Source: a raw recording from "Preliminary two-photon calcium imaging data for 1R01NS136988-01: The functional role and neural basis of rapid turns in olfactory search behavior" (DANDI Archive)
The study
In the fruit fly's central complex, GLNO neurons relay self-motion information through the paired noduli to the EPG compass neurons, which track heading. The authors image left and right GLNO neurons in tethered flying flies during mechanical or visual stimulation simulating rotation at different speeds, to ask how mechanosensation contributes to estimating self-rotation during rapid flight turns (saccades).

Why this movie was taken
It is one of many recordings, here a visual yaw motion session in a 3-day-old female Drosophila (sub-30; R76E11-Gal4 driving UAS-GCaMP7f and UAS-tdTomato). The two noduli lie one above the other; which is the fly's left is not stated. Left panel: GCaMP7f, brighter when calcium rises. Right panel: tdTomato, an activity-independent reference, same field. The file's channel labels appear swapped, so channels were assigned from their dynamics. The clip is a 59.67 s excerpt (157 frames, about 0.38 s apart, each averaging 6 raw frames taken at about 15.7 Hz), background-subtracted and smoothed, with a fixed contrast per panel. No motion or bleaching correction was made for this clip. Stimulus times, wing movements and scale are not given; the view may be rotated or mirrored.

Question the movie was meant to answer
Does GLNO calcium signal in each nodulus change over time during a visual yaw session, and how do the two sides compare, judged against the tdTomato reference?

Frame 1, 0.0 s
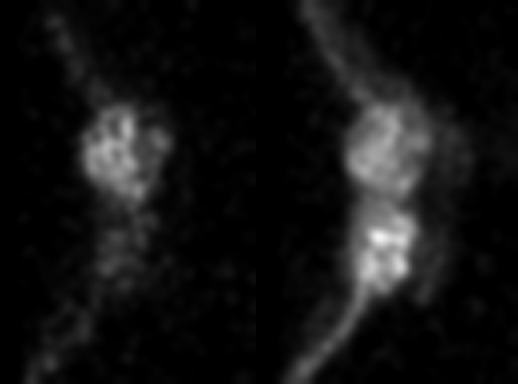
The two noduli are a pair of small midline neuropils where GLNO neurons from each side of the brain deliver self-motion signals to the compass. Each GLNO axon ends in a dense arbor in one nodulus. From other work, GLNO cells contact PEN neurons there, and PEN neurons push the EPG activity bump around when the fly turns; unequal drive to the two noduli can therefore encode the direction and speed of yaw. This session asks whether visual rotation alone shifts that left-right balance. GCaMP7f reports calcium entering the terminals as they fire, while tdTomato shows how much labelled arbor is present.

At the start, the two sides are already unequal. The upper nodulus holds high calcium throughout a lumpy arbor, probably clusters of boutons, while the lower nodulus and both incoming axon tracts are faint. The tdTomato runs the other way, brightest in the lower arbor, so the lower side's weak GCaMP7f is not explained by missing or out-of-focus terminals. The upper GLNO terminals are thus probably the more active, although unequal expression of the two proteins could contribute. Without stimulus times, a response to rotation cannot be told from a resting or flight-related bias.

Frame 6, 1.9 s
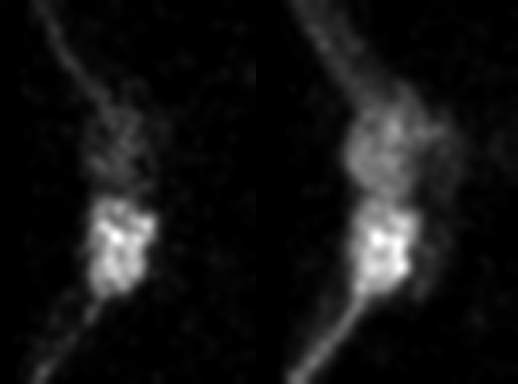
The two GLNO populations have swapped activity, reversing the left-right imbalance sent to the compass. Calcium in the upper terminals stays high for about the first second, is falling by 1.5 s, and is low by 1.9 s. The lower terminals are still faint at 1.5 s, then fill with calcium across the whole arbor within a single 0.38 s frame interval. Both tdTomato arbors keep nearly the same brightness, so movement or focus cannot explain the exchange. The reversal also makes fixed expression differences an unlikely main cause of the opening asymmetry.

The sudden rise suggests the lower GLNO cells began a strong burst of firing, while the upper signal probably fades as those cells fall quiet and calcium is cleared and unbinds from GCaMP7f. Such push-pull behaviour could come from opposite direction tuning, perhaps sharpened by inhibition between the sides. A reversal of visual yaw is a likely trigger, but an attempted turn by the fly could do the same.

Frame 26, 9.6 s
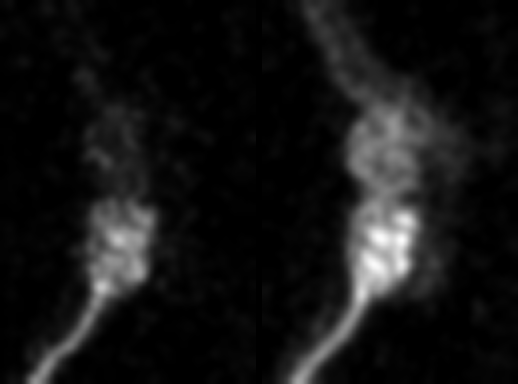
The lower GLNO population keeps control of the left-right balance for the whole interval, but its drive collapses almost completely in the middle and then restarts. Calcium in its terminals climbs to a peak near 3.1 s, winds down over more than two seconds to nearly its quiet level at 5.4 s, refills by 6.1 s, stays high until about 9.2 s and is intermediate by 9.6 s. The lower tdTomato arbor changes far less, so these swings are mostly calcium. The slow fall outlasts GCaMP7f itself, which in fly visual neurons halves in about 0.3 s (PMC10060165), so the cells probably slowed their firing gradually instead of stopping at once.

The upper terminals lose their remaining signal and stay near baseline even at 5.4 s. So the two sides do not simply mirror each other: quiet on one does not release the other, which fits absent excitation above. Changing rotation speed, adaptation or wing-steering bouts could each cause the variation.

The lower axon, faint at 1.9 s, carries clear calcium by 3.1 s, probably as sustained spiking accumulates calcium there more slowly than in terminals. Its later flicker partly follows tdTomato, so slight focus shifts may contribute.

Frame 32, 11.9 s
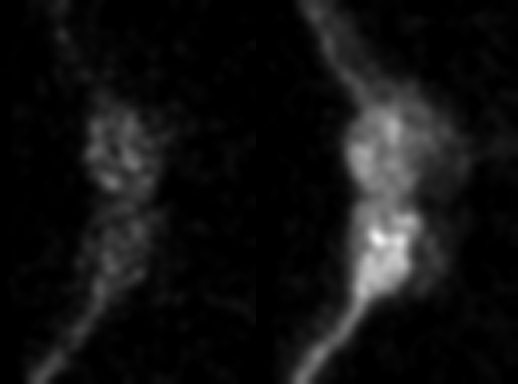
The lower GLNO population makes one more burst and then falls quiet, and the left-right balance tips back toward the upper side. Calcium in the lower terminals jumps by 10.3 s, stays high at 10.7 s, has fallen steeply by 11.1 s and is weak by 11.9 s. The upper terminals stay near baseline through the burst, show a hint of signal at 11.5 s, and are clearly active, though only modestly, by 11.9 s. The tdTomato arbors change only slightly, so focus cannot explain these opposite swings.

As in the first exchange, the fall on one side precedes the clear rise on the other. GCaMP7f decay lags the end of firing, so the lower cells probably quieted even sooner. Release from inhibition could contribute, but the lower lull near 5.4 s did not wake the upper side, so the upper cells probably also need fresh excitation, perhaps from reversed visual motion or an attempted turn.

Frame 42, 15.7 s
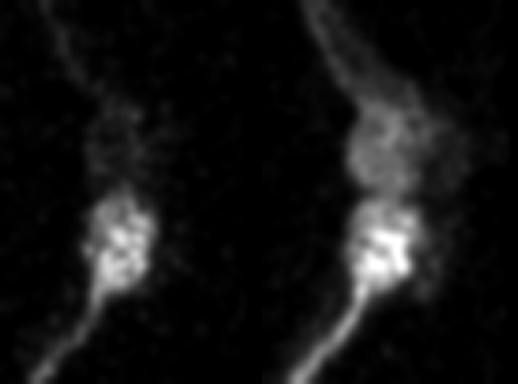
The upper GLNO population drives its nodulus for only about two seconds before control returns to the lower side. Calcium in the upper terminals is strong by 12.6 s, eases slightly at 13.0 s, recovers at 13.8 s, falls to about half its peak by 14.5 to 14.9 s and is near baseline by 15.7 s. Its axon brightens alongside, consistent with spikes reaching the arbor. The lower terminals stay weak until 14.9 s, then refill over two frames, with most of the rise by 15.3 s.

The upper side has already lost much of its drive before the lower side stirs, again suggesting that each needs its own excitation, perhaps with cross-inhibition sharpening the contrast. The lower side's earlier turn was several times longer. Unequal phases of the visual motion could produce that, and so could steering attempts or a bias in this fly; the stimulus schedule is not given.

The tdTomato shifts the same way at 15.7 s, perhaps through focus or bleed-through, but far too little to explain the exchange.

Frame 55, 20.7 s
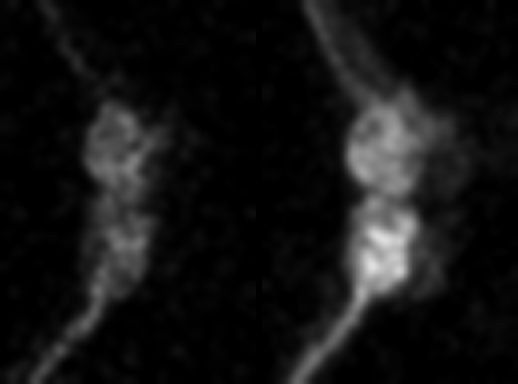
The lower GLNO population holds the left-right balance for about five seconds in two equally strong bursts, separated by a partial handover, and then lets go, leaving the two sides nearly matched. Calcium in its terminals peaks near 16.8 s, falls to well under half by 17.6 to 18.0 s, climbs again to a peak at 18.7 to 19.1 s, is falling by 19.9 s and is weak by 20.7 s.

During the dip the upper terminals gain a little calcium, about a quarter of their usual rise, and lose it again by 19.1 s as the lower side recovers. This differs from the lull near 5.4 s, when the upper side stayed at baseline. Partial release from inhibition could explain it, but so could brief excitation of the upper cells by a weak visual reversal or an abandoned steering attempt.

By 20.7 s the upper terminals are modestly active across their arbor. This is probably a crossover rather than a stable balance: GCaMP7f is still unloading calcium below while new firing fills the terminals above. The tdTomato shifts in the same direction, too little to account for the lower side's collapse.

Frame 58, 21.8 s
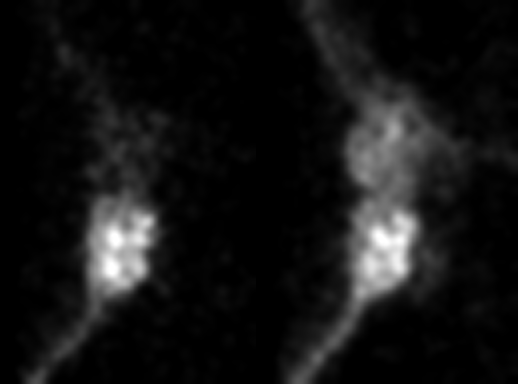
The upper GLNO population leads only briefly before the lower one takes the left-right balance back. By 21.0 s calcium has risen slightly in the upper terminals and fallen further in the lower ones, so the near match at 20.7 s was indeed a crossover. By 21.4 s the upper arbor is patchy and fading while the lower arbor refills, and by 21.8 s the lower terminals are very bright and the upper ones near baseline.

In this exchange one side rises before the other has emptied, so one side need not fade first. Slow calcium unloading, or a switch within the averaged frame, could produce the overlap without simultaneous firing. The lower axon stays modest while its arbor fills, consistent with faster calcium build-up in terminals. The upper tdTomato dims somewhat, so focus or bleed-through may exaggerate its loss but cannot explain the whole exchange.

So short an upper episode suggests a brief steering attempt or fast visual reversal, though neither is shown.

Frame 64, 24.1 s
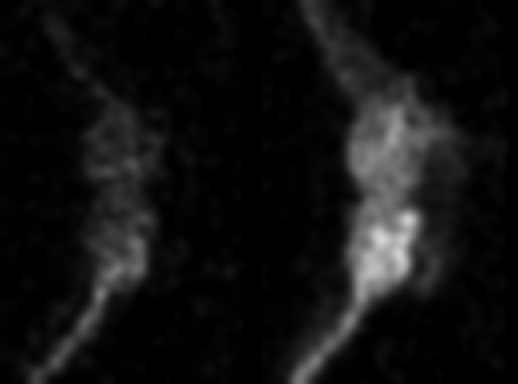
The lower GLNO population sustains its drive for just over a second, then shuts down and leaves both noduli with little calcium. Its terminals stay very bright through 23.0 s, drop sharply by 23.3 s, and fade through 23.7 s to a weak signal at 24.1 s. A decline spread over about a second could follow a fairly abrupt stop in firing, because calcium clearance and GCaMP7f unbinding outlast the spikes. The lower tdTomato dims by about a fifth while GCaMP7f loses two thirds, so most of the loss is calcium.

The lower axon brightens after the arbor has filled and at 24.1 s still matches or exceeds the fading terminals. This supports slower calcium build-up, and now slower clearance, in the axon than in the boutons.

The upper terminals stay near baseline during the collapse and gain only a hint of signal, along with their axon, at 24.1 s. Slightly brighter upper tdTomato makes that hint uncertain. It may be the start of another crossover, but here the lower side clearly fades first, so the order of exchange varies between turns.

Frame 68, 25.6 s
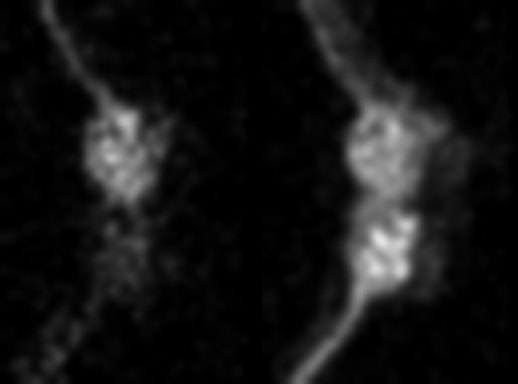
The upper GLNO population takes over the left-right balance after a short lull, reversing the signal offered to the compass. Both arbors are weak at 24.5 s. The upper terminals then fill with calcium across the whole arbor by 24.9 s, reach nearly full strength by 25.2 s and hold it at 25.6 s, while the lower terminals sink toward baseline. The upper tdTomato brightens by about a quarter while GCaMP7f more than triples, so focus or bleed-through does not explain the exchange.

The faint upper signal at 24.1 s was probably not the start of the crossover, because it had not grown by 24.5 s. The lull again suggests that falling activity below is not enough to start the upper cells, which probably need new excitation of their own. Their rise, about half of its range in one frame, is nearly as quick as several of the lower side's earlier refills, fitting a strong burst of firing here too.

The upper axon clearly brightens only by 25.2 to 25.6 s, after its terminals. The lower axon holds calcium through 24.5 s, then largely loses it while its tdTomato persists, supporting slower axonal build-up and clearance on both sides.

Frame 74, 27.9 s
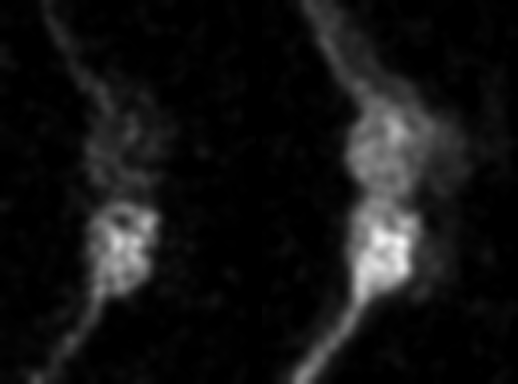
The upper GLNO population holds the left-right balance for about two more seconds, then hands it back to the lower side within roughly two frames. Calcium in the upper terminals eases by about a quarter by 26.4 s, partly recovers at 26.8 to 27.2 s, falls at 27.5 s and is near baseline by 27.9 s. The lower terminals stay weak through the dip, gain a little at 27.5 s, then surge across the arbor by 27.9 s. Mild easing above therefore does not release the lower cells; both sides probably need their own excitation.

The overlap at 27.5 s could be a switch within an averaged frame or slow calcium unloading. The upper axon keeps signal comparable to its emptied terminals, supporting slower axonal clearance.

The tdTomato shifts the same way at 27.9 s, as at 15.7 s, so bleed-through or turn-linked movement is possible, but too small to explain the exchange.

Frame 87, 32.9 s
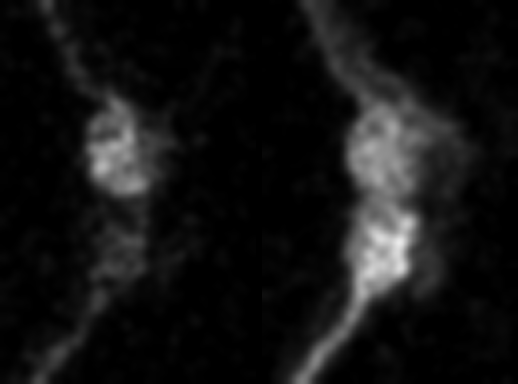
The lower GLNO population drives its nodulus through a strong burst and a weaker second one, then yields the left-right balance to the upper side. Calcium in the lower terminals climbs to a peak near 29.1 s, is very low by 30.6 s, partly recovers by 31.4 s, and fades through 32.1 s to a weak signal at 32.9 s. The lower tdTomato brightens slightly at the peak but stays strong during the dip, so the collapse is mostly calcium.

The upper terminals stay near baseline through that deep dip, more evidence that quiet below does not by itself start the upper cells. They gain only a hint by 32.1 s, then take on about half their usual rise by 32.5 s and fill across the arbor by 32.9 s, probably from fresh excitation.

The lower axon still outshines its terminals at 30.6 s, again fitting slower axonal clearance. Paused rotation or separate steering attempts could explain the two bursts.

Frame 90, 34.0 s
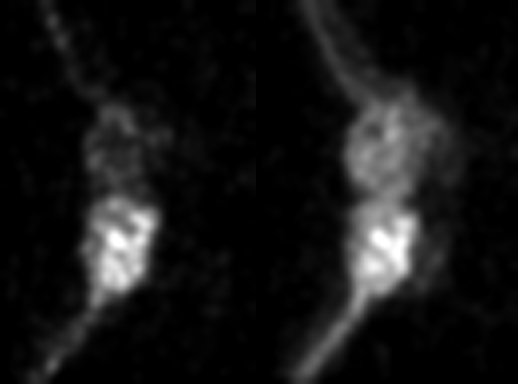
The lower GLNO population abruptly takes the left-right balance back, ending an upper episode that was clear for little more than a second. Calcium in the upper terminals eases from 33.3 s, still holds about three quarters of its level at 33.7 s, and drops to less than half by 34.0 s. The lower terminals stay weak through 33.7 s, then fill across the whole arbor within one frame interval, one of the steepest rises so far. The lower tdTomato brightens at 34.0 s, but far less, and the upper tdTomato changes little, so focus or bleed-through cannot explain the exchange.

Upper firing therefore probably began to wane before strong excitation reached the lower cells, but most of its fall comes in the same frame as the lower surge. A reversed input reaching both sides together, or inhibition from the lower side, could produce that. The lower axon, faint at 33.7 s, gains only modest signal as its arbor fills, as in earlier surges. So short an upper turn resembles the one near 21 s, and again could reflect a brief steering attempt or a visual reversal.

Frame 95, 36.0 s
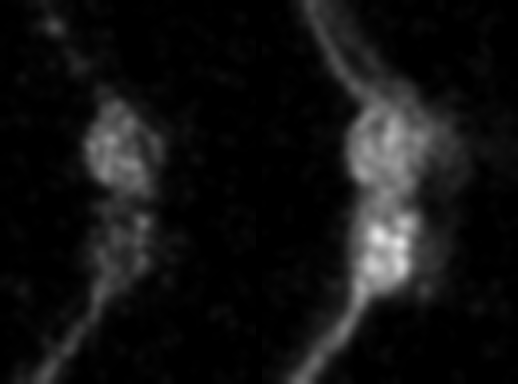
The lower GLNO population drives its nodulus for about one more second, winds down gradually, and then passes the left-right balance to the upper side. Calcium in the lower terminals peaks at 34.4 s, eases through 34.8 and 35.2 s, drops to intermediate by 35.6 s and is weak by 36.0 s. The early easing suggests firing slowed before it stopped, perhaps through adaptation or slowing rotation, although calcium clearance blurs the timing.

The upper terminals stay near baseline until 35.6 s, then gain about half of their usual range across the arbor within one frame interval, as abruptly as many of the lower surges. Fresh excitation is the likely trigger, but inhibition falling past a threshold could also contribute.

The lower axon keeps signal at least comparable to its emptied terminals, again fitting slower axonal clearance. Lower tdTomato dims as its GCaMP7f falls, so bleed-through or a slight focus shift may colour the final loss, but cannot explain the upper rise.

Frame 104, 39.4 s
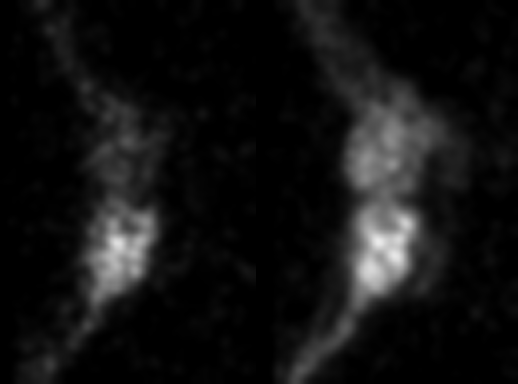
The upper GLNO population leads for about three seconds, interrupted by a partial crossover, before the lower side abruptly takes the left-right balance back. Calcium in the upper terminals weakens by 37.1 s while the lower terminals gain a modest amount, leaving the two nearly matched. The upper side then recovers to a peak near 38.2 s as the lower one sinks again. Both tdTomato arbors dim together at 37.1 s, so a focus shift accounts for part of the upper dip, but the lower gain runs against that dimming and is calcium. The balance is therefore not strictly all-or-none: both populations can be moderately active together, or alternate faster than GCaMP7f and frame averaging resolve. Slowed rotation or a brief, abandoned steering attempt could produce this.

Unlike most earlier dips, this one came with activity on the other side, as at 17.6 to 18.0 s, so partial release from inhibition remains possible. The upper signal drops again at 39.0 s, but tdTomato dims on both sides and the lower axon nearly drops out of focus, so part of that easing is not calcium. The full lower surge appears at 39.4 s, probably needing strong fresh excitation. Lower tdTomato partly recovers then, which may exaggerate the surge but is too little to explain it. The lower axon again lags its filled arbor.

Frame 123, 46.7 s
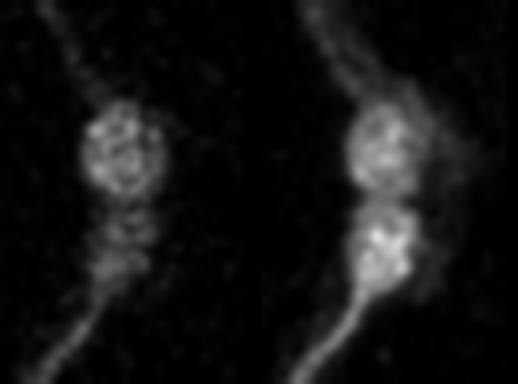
The lower GLNO population holds the left-right balance for nearly seven seconds, one of its longer runs here, then yields to the upper side by 46.7 s. Its drive again comes in waves: calcium in the lower terminals is very high at 40.5 s, sits at little more than half that from 41.7 to 43.2 s apart from a brief partial recovery at 42.8 s, is high at 44.0 s, and is high again from 44.8 to 45.5 s. A one-frame drop at 44.4 s coincides with dimming of both tdTomato arbors, so focus probably exaggerates it. The lower tdTomato stays strong at 41.7 s, so the longer trough is mostly calcium. Varying rotation speed or repeated steering attempts could produce the waves.

The upper terminals stay near baseline through almost all of this trough, although the lower cells were still moderately active, so it says little about release from inhibition. They show a faint signal at 45.5 s while the lower side is still strong, and fill across the arbor by 46.7 s as the lower terminals collapse. The tdTomato changes are too small to explain this reversal. The lower axon still matches its emptied terminals, consistent with slower axonal clearance.

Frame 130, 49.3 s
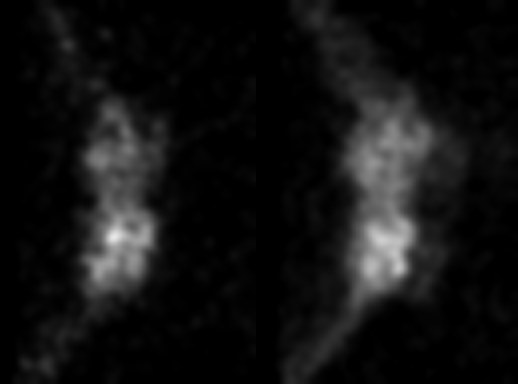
The upper GLNO population holds the left-right balance for roughly two seconds at waning strength, with a brief partial crossover, before the lower side takes the brighter signal. Calcium in the upper terminals is strong through 47.4 s, lower from 47.8 to 48.2 s, and still moderate at 49.0 s. As the upper side eases, the lower terminals gain modest calcium at 47.8 s, sink to their weakest near 48.6 s, then rise in two steps, matching the upper side at 49.0 s and clearly outshining it by 49.3 s. Partial easing above can therefore be accompanied by brief activity below, as at 37.1 s, without a full switch.

The lower cells begin their lasting rise before the upper terminals empty, so their new drive probably does not require complete silence on the other side. Slow calcium unloading could still hide an earlier stop in upper firing. Reversed visual motion or a steering attempt could supply the excitation.

Both tdTomato arbors dim and blur by 49.3 s, so a focus shift probably exaggerates the upper loss. It cannot produce the lower rise, but it makes the faint lower axon unreliable evidence of delayed calcium build-up here.

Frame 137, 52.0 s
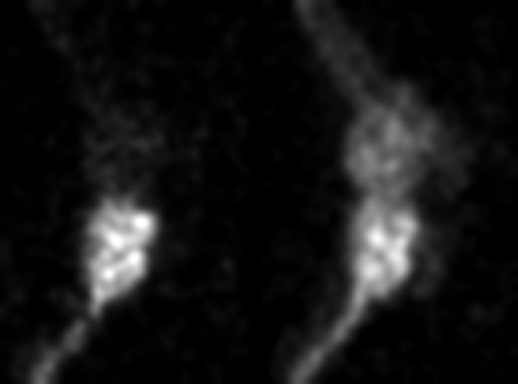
The lower GLNO population completes its takeover slowly, sharing the drive with the upper side before it strengthens. The upper terminals do not simply fade: their calcium rebounds at 49.7 s to most of its earlier level while the lower terminals also hold moderate calcium, then falls by 50.1 s and is near baseline by 51.3 s. Upper tdTomato rises far less at 49.7 s, so the rebound is probably a last bout of upper firing, although focus was still recovering. For about a second both populations are therefore active together, or alternate too fast to separate.

The lower terminals climb to a first high at 50.1 s, ease a little by 51.3 s, then reach very high calcium across the arbor at 52.0 s. The lower tdTomato rises less, so most of this is calcium. That slight easing does not interrupt the upper side's decline. The lower axon reappears by 49.7 s with little change in its arbor, so focus probably hid it earlier, and it brightens further by 52.0 s. Gradually reversing or accelerating rotation, or a steering attempt, could produce this slow handover.

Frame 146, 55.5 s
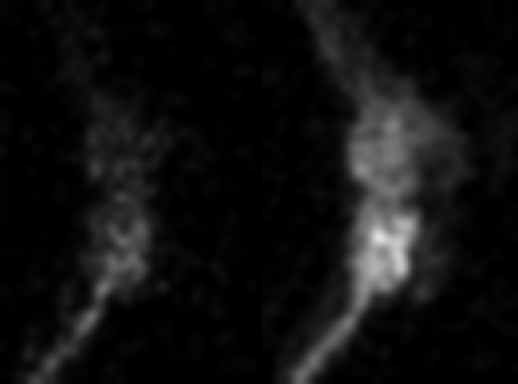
The lower GLNO population sustains its drive for nearly three more seconds, then falls quiet without the upper side taking over, so the left-right signal to the compass shrinks instead of reversing. Calcium in the lower terminals stays very high through 53.2 s, eases for one frame at 53.6 s, returns to near its earlier level from 53.9 to 54.7 s, then falls to intermediate at 55.1 s and weak at 55.5 s. The lower tdTomato arbor stays bright, dimming only about a tenth, so this loss is calcium: firing probably stopped or slowed sharply after 54.7 s, with clearance and GCaMP7f unbinding trailing behind.

The upper terminals stay near baseline through the dip and show at most a hint of signal at 55.5 s, too faint to call a crossover. The state resembles the lull near 24.1 to 24.5 s, again suggesting that quiet below is not enough to start the upper cells. Paused or slowed rotation, or the end of a steering attempt, could explain it. The lower axon now outshines most of its emptied arbor, again fitting slower axonal clearance.

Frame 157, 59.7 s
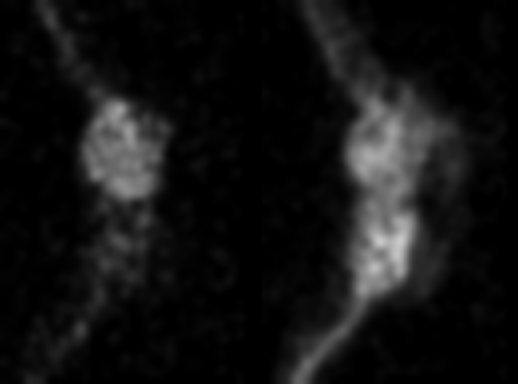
The lower GLNO population resumes firing after its pause, bursts again, and then hands the left-right balance to the upper side. Its terminals stay quiet at 55.8 s, refill by 56.2 s, reach high calcium at 57.0 to 57.4 s, though less than in its strongest earlier bursts, and are weak by 58.1 s, so the silence at 55.5 s was only a pause. A lull therefore does not commit the system to switch sides; whichever population is next excited probably takes the lead.

The upper terminals stay near baseline through the pause and the burst, gain modest calcium at 58.1 s as the lower side collapses, fill across the arbor by 58.5 s and stay strong to 59.7 s. The upper axon is clear by 58.9 s, after its terminals, consistent with spikes arriving and slower axonal build-up. The tdTomato arbors shift in the same directions, too little to explain the reversal.

Across the clip, the two sides mostly alternate, with longer lower bouts and brief overlaps or lulls. The longer upper episodes begin near 12, 25, 36, 46 and 58 s, roughly every 12 s, with two shorter ones between. A rhythm that regular fits opposite direction tuning driven by a repeating visual stimulus, with steering attempts perhaps adding the shorter switches, but without stimulus or wing records the two remain inseparable.

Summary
GLNO neurons bring self-motion signals from each side of the brain into the paired noduli. From other work, they contact PEN neurons there (PMC9477501), which shift the EPG compass bump and differ between noduli according to turn velocity (PMC5440168), so a left-right imbalance can signal yaw. Here the two terminal arbors mostly alternated. The upper GLNO population led at 0-1.5 s, then around 12-14.5 s, 21 s, 25-27.5 s, 33 s, 36-39 s and 47-49 s, and again from about 58.5 s. The lower population led for most of the time between, with runs of about nine seconds from 1.9 s and nearly seven from 39.4 s. Its calcium came in waves, falling almost to its quiet level at 5.4 s. On both sides many takeovers covered about half of an arbor's calcium range within one 0.38 s frame interval, and the steepest, on the lower side at 1.9 and 34.0 s, about four fifths, probably through strong bursts of firing. Some exchanges passed through a lull (24.1-24.5 s) and others through shared activity (20.7, 37.1, 49.0-49.7 s). The pause at 55.5-55.8 s ended with the lower side resuming, so quiet did not commit the system to switch.

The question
The movie answers it partly. It clearly shows that GLNO calcium changes in both noduli, in strong opposition (correlation about -0.8): the upper terminals dominate at 0.0, 46.7 and 59.7 s, the lower at 27.9 s, and they nearly match at 20.7 s. Both tdTomato arbors persist in all these frames. Each arbor's tdTomato rises and falls with its own GCaMP7f by up to about a quarter, as bleed-through would, far too little to explain the reversals; separate dimming of both arbors marks focus losses near 37-39, 44 and 49 s. Unequal expression makes absolute strengths hard to compare between sides.

The balance swings with a period near 12 s. The same 12 to 13 s rhythm appears in a second visual yaw recording of this fly and in those of two other flies, and in neither of two mechanosensory recordings from other flies. That makes a repeating visual stimulus the likely pacemaker. Without stimulus times or wing records, the movie still cannot prove it, separate a direct visual response from the steering it evokes, or say which rotation direction each side prefers.

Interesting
Deep quiet on the lower side often failed to wake the upper one, as at 5.4, 30.6 and 55.5-55.8 s. Each side probably needs its own excitation. Cross-inhibition could still sharpen the contrast, since the upper side rose slightly during the lower dip at 17.6-18.0 s. I am moderately confident. Silencing one side optogenetically while imaging the other, with and without visual motion, would test this.

Both axons followed their arbors by about one frame (0.4 s), also after correction by tdTomato, and the same lag appears in this fly's other recording. The lower axon also outlasted its terminals, matching or outshining them at 24.1, 30.6, 46.7 and 55.5 s. Calcium may build and clear more slowly in axons than in boutons. I am fairly confident of the lag, less of its cause. Faster imaging of both compartments with brief evoked spikes would test it.

The lower population was the brighter side about 70% of the time. In this fly's other visual recording the two sides split the time almost evenly, so the imbalance is probably not a fixed asymmetry of the fly or its labelling. It could reflect a passing turning bias, repeated steering attempts or the part of the stimulus sampled. Aligning calcium to wing and stimulus records across flies, with mirrored stimuli, would separate these.

